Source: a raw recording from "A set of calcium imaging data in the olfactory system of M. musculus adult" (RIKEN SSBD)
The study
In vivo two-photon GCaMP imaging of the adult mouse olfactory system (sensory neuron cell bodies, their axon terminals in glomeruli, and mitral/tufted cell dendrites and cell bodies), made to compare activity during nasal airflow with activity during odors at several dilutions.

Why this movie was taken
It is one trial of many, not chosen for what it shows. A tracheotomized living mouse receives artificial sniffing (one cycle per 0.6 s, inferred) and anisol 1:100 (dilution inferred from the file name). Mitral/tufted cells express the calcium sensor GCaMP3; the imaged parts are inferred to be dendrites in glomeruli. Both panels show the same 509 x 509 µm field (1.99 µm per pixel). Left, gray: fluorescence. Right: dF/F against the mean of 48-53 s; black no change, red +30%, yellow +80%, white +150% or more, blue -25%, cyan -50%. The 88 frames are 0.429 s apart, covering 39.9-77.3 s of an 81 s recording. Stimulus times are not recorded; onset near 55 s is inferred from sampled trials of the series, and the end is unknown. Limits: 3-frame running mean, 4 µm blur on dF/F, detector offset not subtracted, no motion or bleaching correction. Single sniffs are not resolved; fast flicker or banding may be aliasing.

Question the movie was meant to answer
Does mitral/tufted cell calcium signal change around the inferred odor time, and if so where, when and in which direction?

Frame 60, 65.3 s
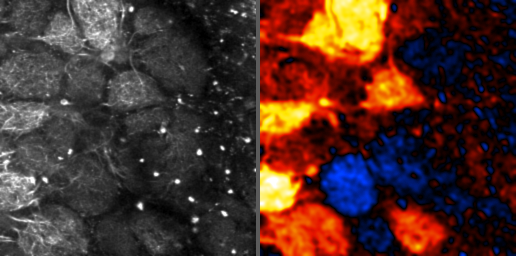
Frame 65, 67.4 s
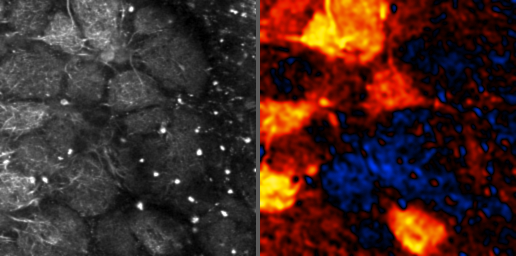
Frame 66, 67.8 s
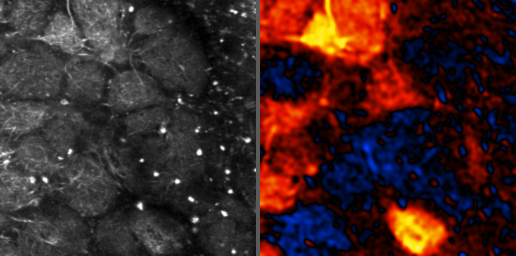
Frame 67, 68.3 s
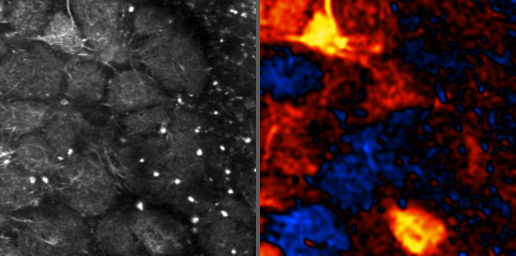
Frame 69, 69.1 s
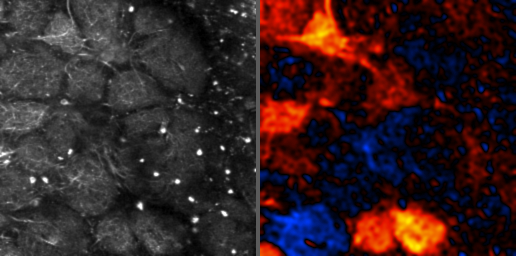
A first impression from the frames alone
Neighbouring glomeruli trade activity: one is low while the other rises, then they swap after the probable odor offset. Seen: the transient glomerulus is strongly excited at 55.4-56.7 s, then falls just below reference by about 62 s while its neighbour climbs from about 27% to 36%. After about 67 s the neighbour peaks first (about 65% at 67.8-68.3 s). The transient one then climbs from about 7% to 80% (68.3-72 s) while the neighbour fades to about 7%. The border between them stays sharp. Bleaching, movement and slow GCaMP3 decay cannot produce a large rise and an exchange of rank. Inference: the two could be coupled by reciprocal inhibition, or their axons could have unrelated on and off kinetics. The earlier notes treat the two rises separately; their ordered exchange is the unexplained part. The summary states that the late rises recur in a second trial.

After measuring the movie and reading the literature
Touching glomeruli swap late activity; link unproven
When a strong odor probably ends, two touching smell-processing units in a mouse brain become active one after the other, in both of two trials; distant units show equally opposite time courses, so the swap alone does not show that the two are linked, although small trial differences leave that open.

What could not be tested comes first: cause. Only two trials of one field exist here, with no sensory-axon, dilution, blank or pharmacology movie. One measurement also went against my reading. Trial-to-trial differences of the two glomeruli are anticorrelated after 60 s (r = -0.54, about 24 effective samples, uncorrected p 0.006), the most negative of 78 ROI pairs. The window is post hoc and 66.5-74 s alone gives p 0.10, but weak coupling stays possible.

The event itself is real, in 2 of 2 trials. One glomerulus gives a large onset response (at least 149%, at the display ceiling), loses it within about 5 s and sits slightly below reference until about 67 s. Its neighbour gives 40%, dips to 22% and settles near 36%. Around 67 s, when sustained glomeruli collapse (inferred odor end), the neighbour jumps to 63% at 67.8 s and then falls. The first climbs from 7% at 68.3 s to 85% at 72.1 s, with a rank swap at 69.1 s in both trials. Baseline never rises more than 6% by the same test. Drift, color scaling, leakage, smoothing or the excerpt cannot produce this; the early peak height is clipped.

"Trade" claims too much. The two rise together at onset, fall together at 57-61 s and after 72 s, and oppose only at 61-72 s. Of 6 distant glomeruli changing by more than 10% in the swap window, 4 oppose the first at r <= -0.88 in both trials, 2 as strongly as the neighbour. Of 9 strongly opposed pairs among 28, 8 do not touch. A falling trace opposes a rising one after any shared offset. The neighbour is already declining before the first is substantially active, and the decline hardly tracks the other's level.

The best reading is individual, reproducible responses to odor clearing, about 65%; coupling contributes with about 20%. Falling concentration passing through hump-shaped dose responses is one candidate mechanism, but the inverse order it predicts is not significant, and only 3 of 13 ROIs show a clear late re-rise, so I do not claim a field-wide sequence.

The nearest opened paper, PMC11908152, reports increasing-then-decreasing concentration responses in nearly half of M/T glomeruli. Off-responses and diverse kinetics are in PMC4219419 and PMC8059884; scarce, distance-independent strong lateral inhibition is in PMC6367436. Left as new is one timed rank exchange in one pair. The source paper could not be opened; the file name points to its Figure S4A-B.

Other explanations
A. Pair-specific inhibitory coupling, alone or added to individual kinetics (about 20% that it contributes materially). For: touching; opposition at 61-72 s; the trial-difference result above. Against: points 1-4; no opposition at onset, 57-61 s or after 72 s; timing test unclear (transient's late rise 0.26 s earlier in trial 8, less than one frame, riser's decline best fitted 0.1 s the other way, yet single level crossings about 0.2 s earlier). PMC6367436 finds strong lateral inhibition scarce and its rate roughly constant with distance to about 1 mm.

B. Falling concentration passing through hump-shaped dose responses; a mechanism within the main explanation (about 35%). For: the transient glomerulus is early at onset and late at offset, the riser the reverse. Against: predicted inverse order not significant over 8 glomeruli (rho -0.32, p 0.43), nor with a clip-free threshold (rho -0.17 to -0.56, p 0.32-0.69). Only 3 of 13 ROIs re-rise by >20% in both trials from a post-66 s low without merely recovering from suppression (transient, riser, Lmid); leftlow and LL start early with little late rise.

C. Broad inhibition in odor, then release (about 25%, compatible with B). For: one glomerulus is suppressed throughout odor and recovers. Against: late peaks differ in time.

D. Rebound or off-responses within M/T cells (about 20%, compatible with the main explanation). Not separable here.

E. Movement, focus, bleaching, leakage, slow GCaMP3 decay, or processing (under 2%).

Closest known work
Nearest: PMC11908152 (opened, selected passages): two-photon M/T glomeruli in awake mice; nearly half are increasing-then-decreasing with concentration, more so in sensitive ones. Same: heterogeneous excitation and suppression of M/T glomeruli at high concentration. Differs: amplitudes across dilutions during odor; the passages read describe no offset sequence. Left as new: only the repeated, timed rank exchange in one pair of glomeruli near odor end.

PMC4219419 (opened, passages): mitral cells have heterogeneous time courses and occasional off-responses; tufted cells none in almost 1000 pairs. Differs: cell bodies, no ordered pair.

PMC8059884 (opened, passages): glutamate input to M/T dendrites differs by glomerulus and odor, with onset transients, slow rises and prolonged responses. Differs: no biphasic rebound in passages read.

PMC6367436 (opened, passages): strong lateral inhibition scarce, unrelated to distance. Differs: optogenetics and spikes.

PMC3578271 (opened, passages): off-responses in juxtaglomerular neurons. Differs: cell class.

PMC8127944, PMC7335155, PMC4267717 (opened): no matching result in passages read. PMC5719977: my terms gave no match.

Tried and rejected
Drift, duplicated frames, color-scale artefact, border leakage: rejected. Display clipping: real for the onset peak of the transient and several bright glomeruli, so onset amplitudes are floors, but not for the late traces. Smoothing: a 3-frame mean and blur can soften timing and lower sample number but cannot create the rises or swap. Opposition unique to the pair: rejected. First differences in the swap window are only -0.49/-0.24 for the pair, against -0.78/-0.78 for distant topL-Lmid. Riser decline vs transient rise rate: r 0.41/0.42, weak and confounded by shared time. Timing test: inconclusive. Inverse order: not significant. Coupling by trial differences: NOT rejected. One script crashed and was rerun.

